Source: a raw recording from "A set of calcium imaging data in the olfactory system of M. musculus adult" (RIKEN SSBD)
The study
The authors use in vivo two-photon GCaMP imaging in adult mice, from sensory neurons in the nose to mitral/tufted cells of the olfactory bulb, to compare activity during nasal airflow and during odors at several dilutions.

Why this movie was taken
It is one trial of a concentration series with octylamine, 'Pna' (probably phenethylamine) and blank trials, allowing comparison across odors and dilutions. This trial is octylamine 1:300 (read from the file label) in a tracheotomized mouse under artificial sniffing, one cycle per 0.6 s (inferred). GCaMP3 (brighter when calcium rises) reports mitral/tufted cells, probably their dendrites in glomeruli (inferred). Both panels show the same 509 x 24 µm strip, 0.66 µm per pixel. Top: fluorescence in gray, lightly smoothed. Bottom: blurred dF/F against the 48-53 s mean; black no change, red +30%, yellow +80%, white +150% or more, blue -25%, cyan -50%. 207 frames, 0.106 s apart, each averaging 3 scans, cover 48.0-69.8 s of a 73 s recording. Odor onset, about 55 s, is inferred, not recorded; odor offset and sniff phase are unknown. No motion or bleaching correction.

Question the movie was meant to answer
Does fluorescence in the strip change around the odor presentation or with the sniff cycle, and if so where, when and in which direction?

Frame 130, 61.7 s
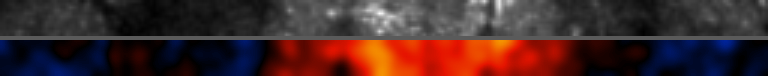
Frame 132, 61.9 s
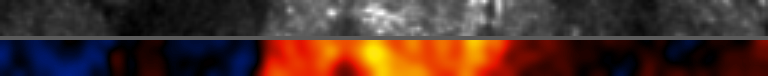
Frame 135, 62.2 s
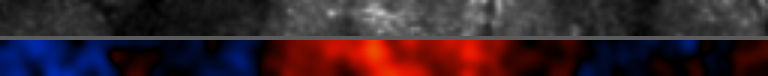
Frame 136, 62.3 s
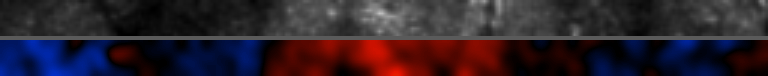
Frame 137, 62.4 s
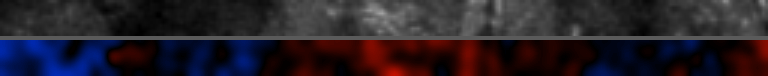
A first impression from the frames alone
A glomerulus passes from excitation to suppression while octylamine still drives its neighbours. The left-hand patch is clearly excited at 56-57 s and weaker by 59.1 s. It lies below its pre-odor mean by 60.0 s and in later troughs, still crests 7-10% above it, then misses its crest at 61.9 s while the first patch and central tufts burst again. It then settles about 10% low and its 0.6 s swings almost vanish. The reversal starts before the response ends elsewhere, so it is not only an after-effect of odor removal. The right-hand patch keeps its rhythm and the blank trial lacks the dip, so bleaching or loss of sniffing is unlikely. Receptor adaptation that abolishes airflow responses, presynaptic inhibition and lateral inhibition all remain possible.

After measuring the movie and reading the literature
Odor silences a glomerulus's airflow rhythm for seconds
After about six seconds of a strong smell, one patch of the mouse smell centre that had answered it lost, for several seconds, the pulse that each artificial breath of plain air normally gives it, although some other patches kept or even gained a pulse.

The mouse is tracheotomized and its nose is ventilated about every 0.6 s. Even plain air makes several glomerular patches pulse, so their 'resting' fluorescence already contains airflow-driven activity.

What is untested comes first: nothing here measures sensory terminals or glutamate, blocks inhibition, or repeats a dilution. The cause is inference, from one mouse.

The left patch responds to octylamine 1:300 with about +70%, fades over five seconds, and after about 61.4 s drops to -23% (gray signal; -10% in the dF/F panel) with its pulse almost gone. Its swing falls to 15, 14 and 3% of its pre-odor size in 3 of 3 octylamine trials, against 83% in the blank and 73% after Pna, and is largely back by 69 s. The right patch pulses throughout. Image shift is negligible, and fixed averaging or blur cannot remove a rhythm from one patch only.

The headline, a switch to suppression while odor still drives the neighbours, fails in 3 of 3 trials. Averaged over sniffs, the left patch stays at or above baseline until 61.3 s, and the troughs read as suppression are no deeper than ordinary pre-odor troughs. The missed crest at 61.9 s is a one-sniff difference as odor clears, shared by excited x 510-570.

Is this a general after-effect of excitation? Among patches with a clear airflow pulse, 7 of 7 patch-trials excited above +100% lose most of it, and 10 of 11 with peaks below +60% keep it. But x 195-255 loses its pulse after octylamine at 1:300 and 1:900 with little or negative net response, and two strongly excited patches with weak pre-odor pulses gain rhythm in 5 of 6 octylamine patch-trials, perhaps from residual odor. Across the strip without its right end, loss does not track excitation at 1:300 (-0.09), though it does moderately in the other three trials. So I keep the claim for the left patch and, cautiously, for strongly pulsing patches.

The best explanation for the left patch is temporary loss of airflow drive. Deconvolution shows that this suffices if calcium decays in 0.25-0.3 s; with faster decay, some inhibition would be needed. Receptor adaptation, terminal depression and bulbar inhibition remain open.

A true change of sign during odor occurs at x 195-255, the Pna-driven patch, in 2 of 3 octylamine trials, earlier at higher concentration. That is the better place to look for lateral inhibition.

The nearest paper opened, PMC8059884, shows concentration-dependent adaptation and calcium suppression matched by glutamate. Post-odor loss of airflow rhythm was not found in print, but the probable source paper (Iwata 2017) could not be opened and may plot it.

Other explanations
1. Reversal during odor by lateral inhibition from still-driven neighbours (first reader's emphasis): about 7% for the left patch. For: one missed crest at 61.9 s. Against: 0 of 3 trials below baseline during odor; dip full-size at weaker dilutions; x 510-570 misses the same crest. It remains reasonable for x 195-255, below baseline during octylamine in 2 of 3 trials, and lateral inhibition outlasting the odor could also explain that patch's lost rhythm.
2. Presynaptic (GABA-B, dopamine) inhibition or glomerular depression: about 30%, overlapping the best explanation in outcome. For: recovers in about 5 s; mostly in excited patches. Nothing here separates it from the nose.
3. Mitral/tufted afterhyperpolarisation or granule-cell inhibition: about 20%. It can lower calcium and gate rhythm; not separable here. It is favoured if decay is 0.15-0.2 s.
4. Loss of artificial sniffing: excluded as a general cause, since the right patch pulses throughout in all 5 movies.
5. Bleaching, drift, saturation or focus: under 5%. Blank and Pna lack the dip, shifts are tiny, and it recovers. Haemodynamic absorption could add to the level but would not erase the rhythm.
6. GCaMP3 saturation or undershoot: unlikely; the patch pulses on top of the odor signal and is flat only after it.
7. Residual odor: likely contributes to pulses gained after odor by x 510-570 and x 268-340, though those of x 268-340 are largest at the weakest dilution (0.080 at 1:8100), so this is unresolved.

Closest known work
Nearest opened: PMC8059884 (passages): glutamate and mitral/tufted calcium imaged together. Adaptation grows with concentration, and suppressive calcium responses nearly always accompany glutamate suppression, attributed to sensory adaptation, receptor-level inhibition or loss of ongoing tufted drive. Same: adaptation and below-baseline signals. Left as new: the after-odor loss of the airflow rhythm in a glomerulus, which the passages read do not follow.
PMC4585128 (opened, passages): 30 s odor reduces later responses for minutes, matched to reduced peripheral input. Same: after-effect of odor. Differs: tests odor responses, not airflow.
PMC13116878 (opened, passages): basal glomerular activity depends on airflow-driven sensory firing; about half of glomeruli have airflow-driven terminals. Differs: no post-odor loss in the passages read.
PMC7378796 (opened, passages): sniff-locking without odor in GCaMP signals. Differs: no after-odor loss in the passages read.
PMC5719977 (opened, passages): Thy1-GCaMP3 mitral cells adapt to a maintained odor. Differs: not airflow.
PMC3610170 (opened, passages): apparent offset responses from sniff changes; here sniffing is artificial.
PMC8474650 (opened, introduction and methods passages; abstract): the bulb adds to adaptation. PMC7335155 (abstract only): receptor antagonism in sensory neurons.
Iwata 2017 Neuron: not found in PMC, not opened.

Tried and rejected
- Reversal before odor offset in the left patch: rejected, 0 of 3.
- Motion or saturation: rejected.
- Post-odor drop scaling with pre-odor swing: no relation in octylamine trials (Spearman -0.14, -0.10, -0.37). This weakens a pure lost-rhythm account outside the left patch.
- Rhythm loss as a general function of excitation: not upheld. With the right end left out, the 1:300 correlation is -0.09; two excited patches gain rhythm.
- Direct decay fit in the left patch: unstable (0.13-0.5 s), so neighbours' decay times were used.
- Dilution ordering of dip size: slight at most (-21, -19, -18%).
- Data handling: averaging 3 scans (0.106 s) passes the 0.6 s cycle alike before and after odor. Blur, gamma and contrast are fixed within the movie and cannot remove a rhythm in one patch after odor. The excluded detector offset changes percentages, not the swing ratio. The excerpt ends at 69.8 s, before full recovery of level; the 24 µm strip in one plane samples only part of each glomerulus.

